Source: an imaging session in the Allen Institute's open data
# Deep visual cortex answers the same flicker with different cells at rest and in arousal

Arousal is often described as a volume knob on the visual cortex. Nearly half a millimetre down in this mouse's primary visual cortex, it also changed which cells were active. While spots flickered on a screen and the mouse sat quietly, a few dozen neurons were intensely active and the tissue around them pulsed about three times a second. Those neurons gave almost no sign of where the spots were. When the pupil widened or the mouse ran, they dropped out, the pulsing shrank, and a larger set of cells took over, many of them signalling particular places on the screen.

The resting circuit also had a rhythm of its own, near 3.7 cycles per second, which large moving patterns brought out. All of this comes from one hour in one animal.

## The circuit and the experiment

The cells are excitatory neurons at nominal depths of 434 to 514 micrometres, probably in upper layer 5. This layer gathers input from the layers above and from the thalamus, the relay between eye and cortex. It sends the result to other cortical areas and to structures below the cortex.

The neurons made GCaMP6s, a protein that brightens when a cell fires, and were imaged six times a second in six planes. Many showed up in several planes, so 786 outlines came down to about 388 distinct cells. Their activity is given as a percentage of each cell's usual brightness, after removing the surrounding glow. That glow, called the tissue signal here, is informative in itself. It pools the activity of many axons, dendrites and out-of-focus cells. Because the planes were visited in turn and shared nearly the same glow, it could be followed 36 times a second.

The mouse, a male of about five months, stood head-fixed on a disc and had no task. It saw drifting stripes (gratings), either filling the screen or confined to a patch. It also saw scattered bright and dark spots, photographs, a two-minute film and five minutes of plain grey. Spots and photographs changed about three times a second. The mouse ran for 19% of the hour, and its pupil was then 59% wider than at rest.

The cells were plainly visual. The film drove repeatable activity in 86% of them, 40% distinguished among full-screen gratings, and 18% had a receptive field, a small region where spots reliably excited them.

## Two groups of cells take turns

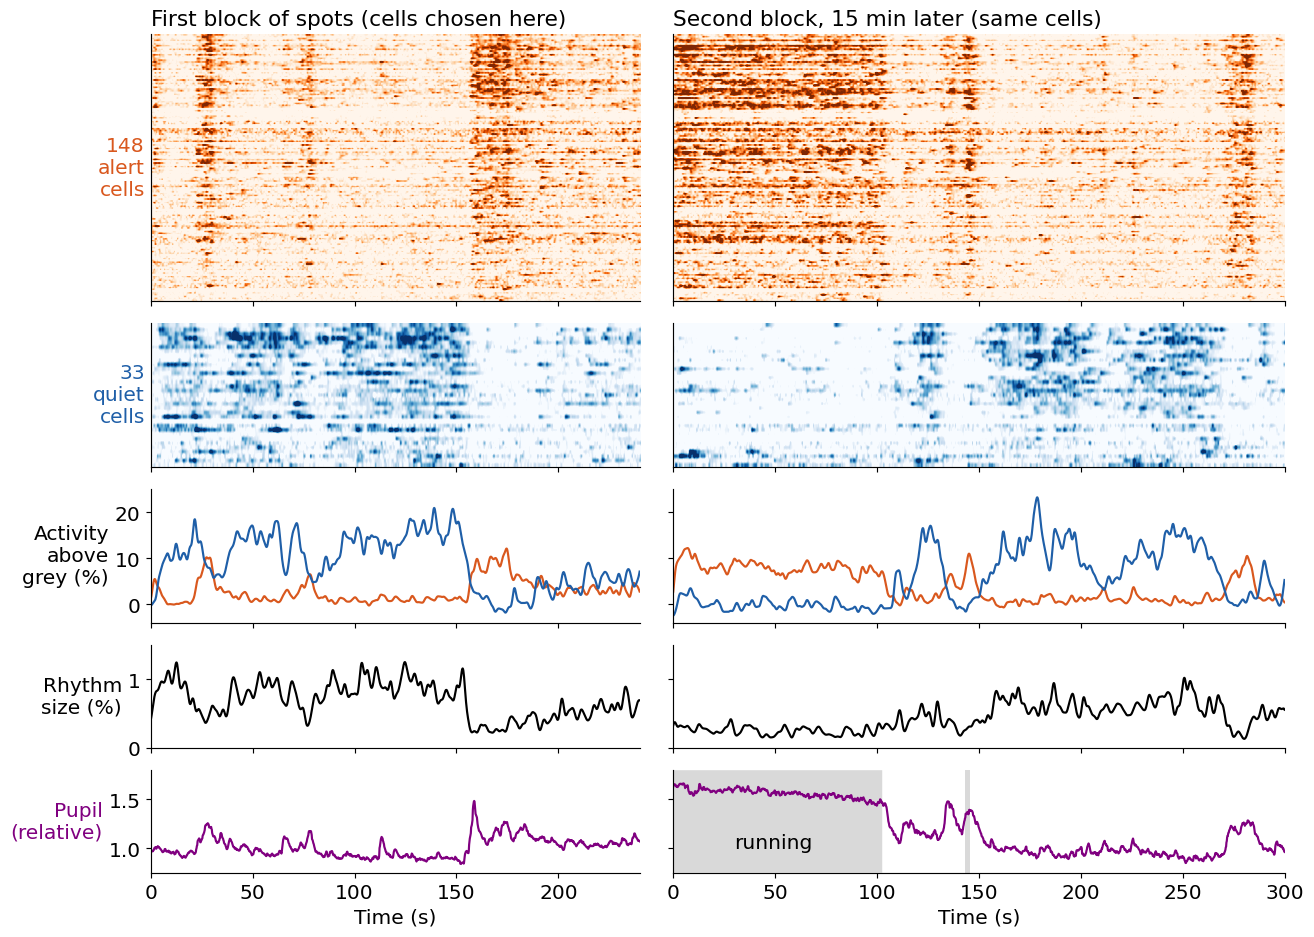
During the first block of spots the mouse did no more than shuffle, but its pupil widened and narrowed. The activity of 148 cells (38%) rose with the pupil, and that of 33 cells (9%) fell. I call them alert cells and quiet cells. The names describe the two ends of a continuous range and do not imply known cell types.

A second block, 15 minutes later, tested this division on fresh data. The mouse ran for the first 100 seconds or so and then stopped. Of the alert cells, 137 were more active during running, and of the quiet cells, 30 were more active at rest. On average the alert cells fell from 8.1% above their grey-screen level to 1.2% when the mouse stopped. The quiet cells rose from their grey-screen level to 9.6% above it. The two group averages were near mirror images, with a correlation of −0.76.

Running therefore pushed the cells the same way as arousal without running. Across all 388 cells, the link to the pupil in the first block predicted the effect of running in the second (rank correlation 0.74). The quiet cells also formed a loose team. At rest, pairs of them fluctuated together with a mean correlation of 0.07, against 0.005 for pairs in general, and this coupling vanished as they fell silent during running.

A shift of focus is an unlikely explanation. The quiet cells showed ordinary calcium transients, with fast rises and slow decays, and were equally dim during running and during rest in front of grey. Their drop during running remained, at about two thirds of its size, even with no correction for the surrounding glow, which itself brightened.

Other work shows that the effect of running on this cortex depends on what is on the screen, and that it acts partly through several classes of inhibitory neuron (Pakan et al., 2016; Dipoppa et al., 2018). A change in inhibition that frees one set of excitatory cells and restrains another could produce this exchange. No inhibitory cells were recorded here.

## Quiet cells need stimulation but seldom signal where a spot is

Rest alone did not activate the quiet cells. In front of grey, with the mouse still and the pupil small, they stayed near their lowest level. Flashed photographs raised them by about 10%, as much as the spots did. Full-screen gratings raised them by 3 to 5%, and the film by only about 1%, even at rest. They did best with a calm animal and repeated abrupt change. How much calm mattered depended on the stimulus: a wide pupil cut their activity by three quarters during spots, but by only about a quarter during photographs.

Yet only 1 of the 33 had a detectable receptive field, compared with 54 of the 148 alert cells. Considering only rest, when the quiet cells were most active, did not help. The film hardly drove them, and their activity repeated poorly from one showing to the next, with a median correlation of 0.10 against 0.36 for alert cells. They were not blind to content, however. Nine distinguished among full-screen gratings, and about a third followed a repeating cycle of 12 photographs, as large a share as among the alert cells.

They were also slow. At the start of the first block of spots, the alert cells jumped by 4.6% within three seconds and then fell back. The quiet cells had hardly moved by then, but stood 12.5% above their grey-screen level after 10 to 25 seconds. Both blocks of photographs produced a build-up too, though the first began with a prompt rise. Among cells with strong signals, the fluctuations of quiet cells lasted about 3.3 seconds, against 1.8 for alert cells, which could reflect longer firing or slower clearing of calcium.

Twenty-one of the 33 were clearest in the shallowest plane, which held 30% of all cells. Depth is poorly resolved here, so this is only a hint. My guess is that they are a class of neuron near the top of layer 5 that fires in bursts, most readily when input arrives in synchronous volleys. The tissue signal suggests that such volleys occurred.

## Large gratings set the resting tissue oscillating

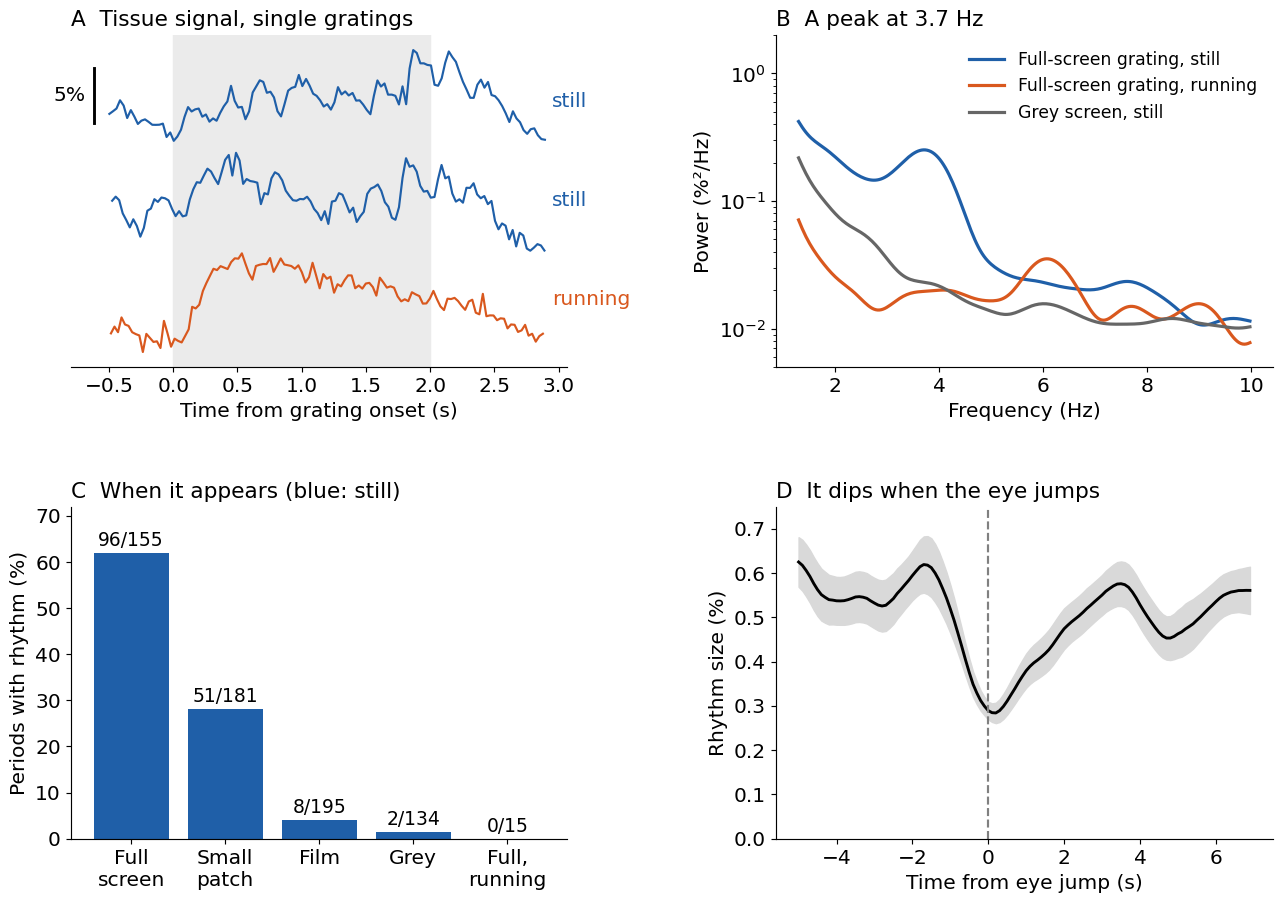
When a full-screen grating drifted past the resting mouse, the tissue signal often broke into waves. Their frequency peaked at about 3.7 Hz (cycles per second) in both grating blocks, some 40 minutes apart. They grew during the stimulus, were largest about 1.5 seconds after its onset, and faded within a second of its end. In the figures, "rhythm size" is the amplitude of the tissue signal between 3 and 4.6 Hz. During spots and photographs it largely reflects the pulse driven by each flash.

Counting only waves larger than almost any seen on grey, the rhythm appeared on 62% of full-screen presentations at rest. It appeared on 28% of patch presentations, in 4% of comparable stretches of film, and on none of the 15 full-screen presentations during running. Coarse stripes evoked it more often than fine ones, 76% against 49%. The contrast between gratings, film and grey held at matched pupil size.

The brain appears to set this tempo. The stripes passed at one cycle per second, and after the first half second the waves no longer lined up across repeats of the same grating. Light leaking from the screen would have stayed in step with the stimulus. A resting mouse breathes at a similar rate, but breathing would hardly depend on stripe width or disappear in front of grey. The small bump at 6 Hz in panel B, by contrast, matches the scanning cycle and is probably instrumental.

The quiet cells were only loosely tied to the rhythm. Their brightness followed its individual cycles about three times as strongly as that of alert cells, but other equally active cells followed it just as well. They were more active on presentations with a stronger rhythm, though the link was modest (correlation 0.21 after allowing for stimulus and pupil).

Cells tuned to gratings responded 24% less to their favourite one when the rhythm was present. Two results argue against saying that the rhythm blocks vision. About half of its association with weaker responses went away once the pupil was taken into account. And the population identified which of 12 directions was shown just as well with the rhythm as without it, 54% against 49% correct.

Electrical recordings have found a prominent 3 to 6 Hz rhythm in the visual cortex of still, awake mice and likened it to the primate alpha rhythm (Senzai et al., 2019). Visual stimuli can evoke it, and it reduces responsiveness (Einstein et al., 2017). It has been tied to the loop between thalamus and cortex (Nestvogel and McCormick, 2022). That loop is the probable source here. One difference is that Einstein and colleagues found their rhythm about equally often in high and low arousal, whereas this one was absent in the single running bout that met gratings. The tissue signal includes light from other depths, so the rhythm cannot be assigned to layer 5 alone.

## Running shrinks the shared pulse and enlarges specific responses

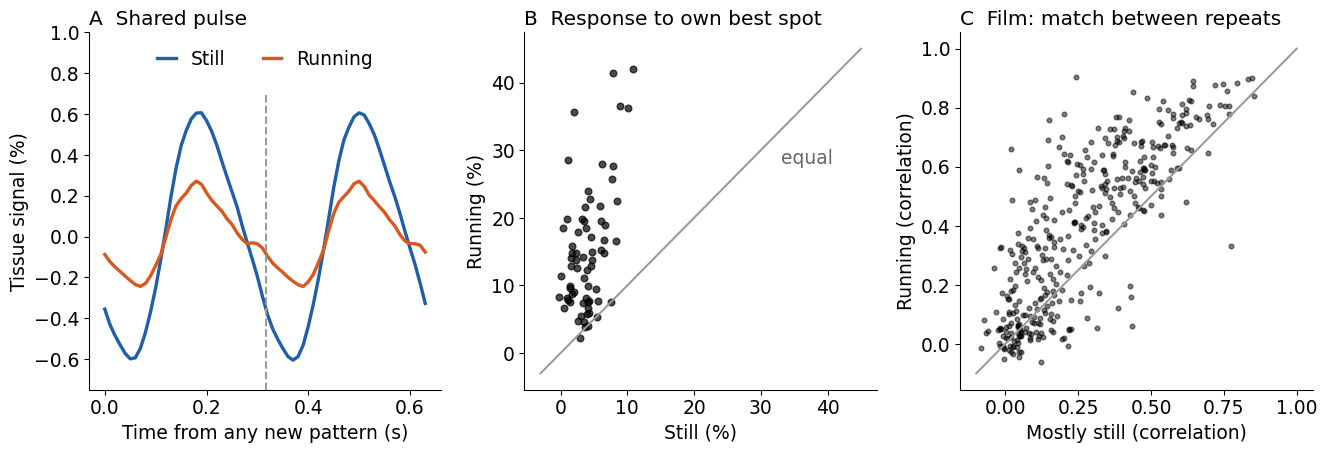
Spots and photographs changed at 3.2 Hz, close to the tissue's own frequency, and the tissue followed them beat for beat. It began to brighten about 60 milliseconds after each new pattern and peaked at about 180. Within the second block of spots, this shared pulse measured 1.2% from trough to peak at rest and only 0.5% during running.

Cells with receptive fields changed in the opposite direction. These 68 cells answered their best spot with a 4.0% rise at rest and a 15.1% rise during running, and 64 of them increased. Equal samples of 333 patterns revealed 46 receptive fields during running but only 5 to 11 at rest. Even the 20 cells picked out for responding at rest more than doubled their response during running.

The running came at the start of the block, so fresh, unadapted cells could have been the explanation. But the start of the first block, when the mouse was not running, gave a response of only 2.9%. The gaze drifted further at rest, which blurs receptive fields, yet with the eye in the same position the response was still about 5% at rest against 15% during running. Responses to favourite gratings also roughly doubled during a separate running bout.

The film showed a milder version. A cell's activity matched between repeats with a median correlation of 0.41 during running and 0.23 when the mouse was mostly still. The population identified the moment in the film to within a second about 89% of the time during running and 74% at rest. The running repeats came earlier in the hour, so time may contribute. The film also evoked almost no rhythm, so loss of the rhythm cannot be the whole reason why running helps.

A plausible reading is that the resting circuit resonates. Each flash recruits a broad volley followed by a pause, whatever the flash contains. Arousal damps the resonance and also strengthens many cells' responses to their own input. Only one flash rate was used, so resonance remains a guess.

## Eye jumps and twitches mark brief awakenings of the circuit

The eye made quick jumps 1.7 times a minute at rest and 11 times a minute during running. Outside running, the average jump came with a small version of the whole switch. Around 35 isolated jumps during flashes or full-screen gratings, the pupil widened by 6% and the rhythm or flash-driven pulse shrank by about a third, and briefly by half (panel D of the rhythm figure). Alert cells gained 1.4 percentage points of activity and quiet cells lost 2.0. The rhythm recovered in about three seconds, while the quiet cells were still low after seven. This fits their slow build-up under flicker.

Fourteen of these jumps came with a twitch of the body that moved the disc, and they carried most of the effect. The pupil then widened by 16% and the quiet cells lost nearly 5 points. When the disc stayed still, the rhythm dipped and the alert cells rose a little, but the pupil and the quiet cells hardly changed.

A jump shifts the image on the retina, which could itself excite cells. But jumps on the featureless grey screen also came with a slightly wider pupil. Most likely a brief surge of arousal moves the eye and interrupts the rhythm, and a stronger one also stirs the body, opens the pupil and turns down the quiet cells.

## Some cells are most active when there is nothing to see

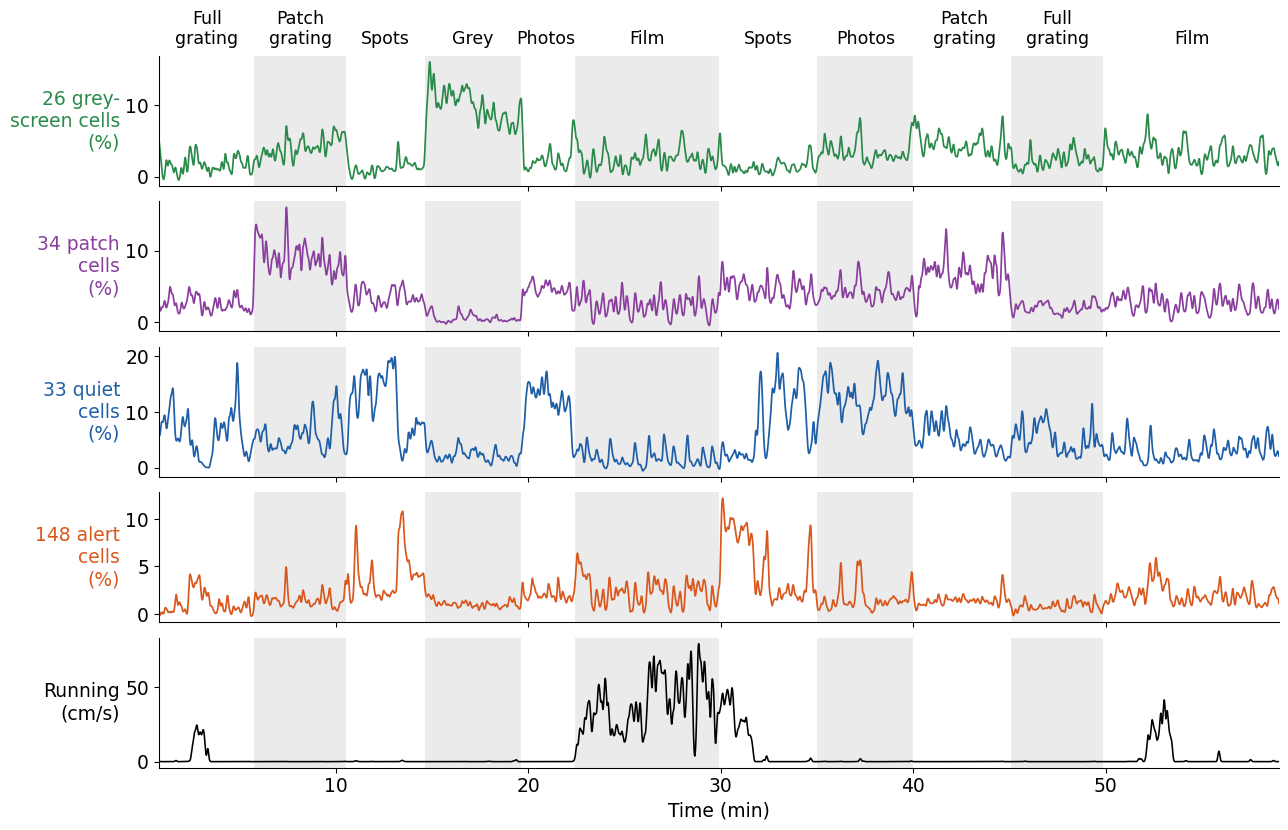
Twenty-six cells (7%) were active on plain grey and suppressed by patterns. In stretches not used to pick them, their activity was 6.1 points lower during full-screen gratings than on grey, and 7.0 points lower during spots. Twenty-five of the 26 were lower during gratings than on grey. The grating patch, which left most of the screen grey, suppressed them less, by 4.0 points.

They came on two to four seconds after the spots ended and shut down within a few seconds when the photographs began. Their activity sagged over the five grey minutes, but it returned in short grey gaps later in the hour, which argues against slow drift. Although 11 were also alert cells, the group took little notice of running: spots lowered it by 7.2 points during running and 7.1 at rest. Twenty-three still followed the film repeatably.

These are probably neurons that fire on their own or from background input, and are held down by inhibition whenever contrast is spread across the visual field. Their targets would learn of a pattern's arrival from a fall in firing.

## A full screen recruits more cells than a patch

A large stimulus commonly suppresses the response of visual cortical neurons to a small one. Here that described only a minority. Full-screen gratings produced tuned responses in 157 cells (about 140 at rest alone), and the patch in 74. Among 210 cells that responded to either, 98 gave at least twice the response to the full screen and 43 gave at least twice the response to the patch. The two sets overlapped. About 70% of the cells tuned to the patch were also tuned to the full screen, with broadly similar preferences, but the size of one response was a weak guide to the other (correlation 0.3 across all cells).

The patch had committed followers. Thirty-four cells were much more active in the first patch block than in the first full-screen block. They stood 7.3% above their grey-screen level in the second patch block, half an hour later, but only 1.6% above it during the full-screen block that followed. Inhibition from the surround probably restrains these cells. The larger group may pool input over a wide region, as the long horizontal connections of deep layers would allow. The patch may also have missed some receptive fields, especially as the eye wandered, so the preference for large stimuli could be overstated.

## What this hour suggests

This small volume held overlapping sets of cells for a blank screen, a local pattern, a wide pattern, and flicker seen at rest. Their preferences were stable: the pattern of average activity across cells correlated at about 0.9 between two resting blocks of the same stimulus, and at 0.4 to 0.7 between different stimuli.

The conclusions about running rest on three main bouts, and calcium signals miss weak firing. Where the quiet cells send their axons is unknown. If they have their own targets, then a change in arousal would alter which parts of the brain hear from this cortex, as well as how much visual detail they receive.

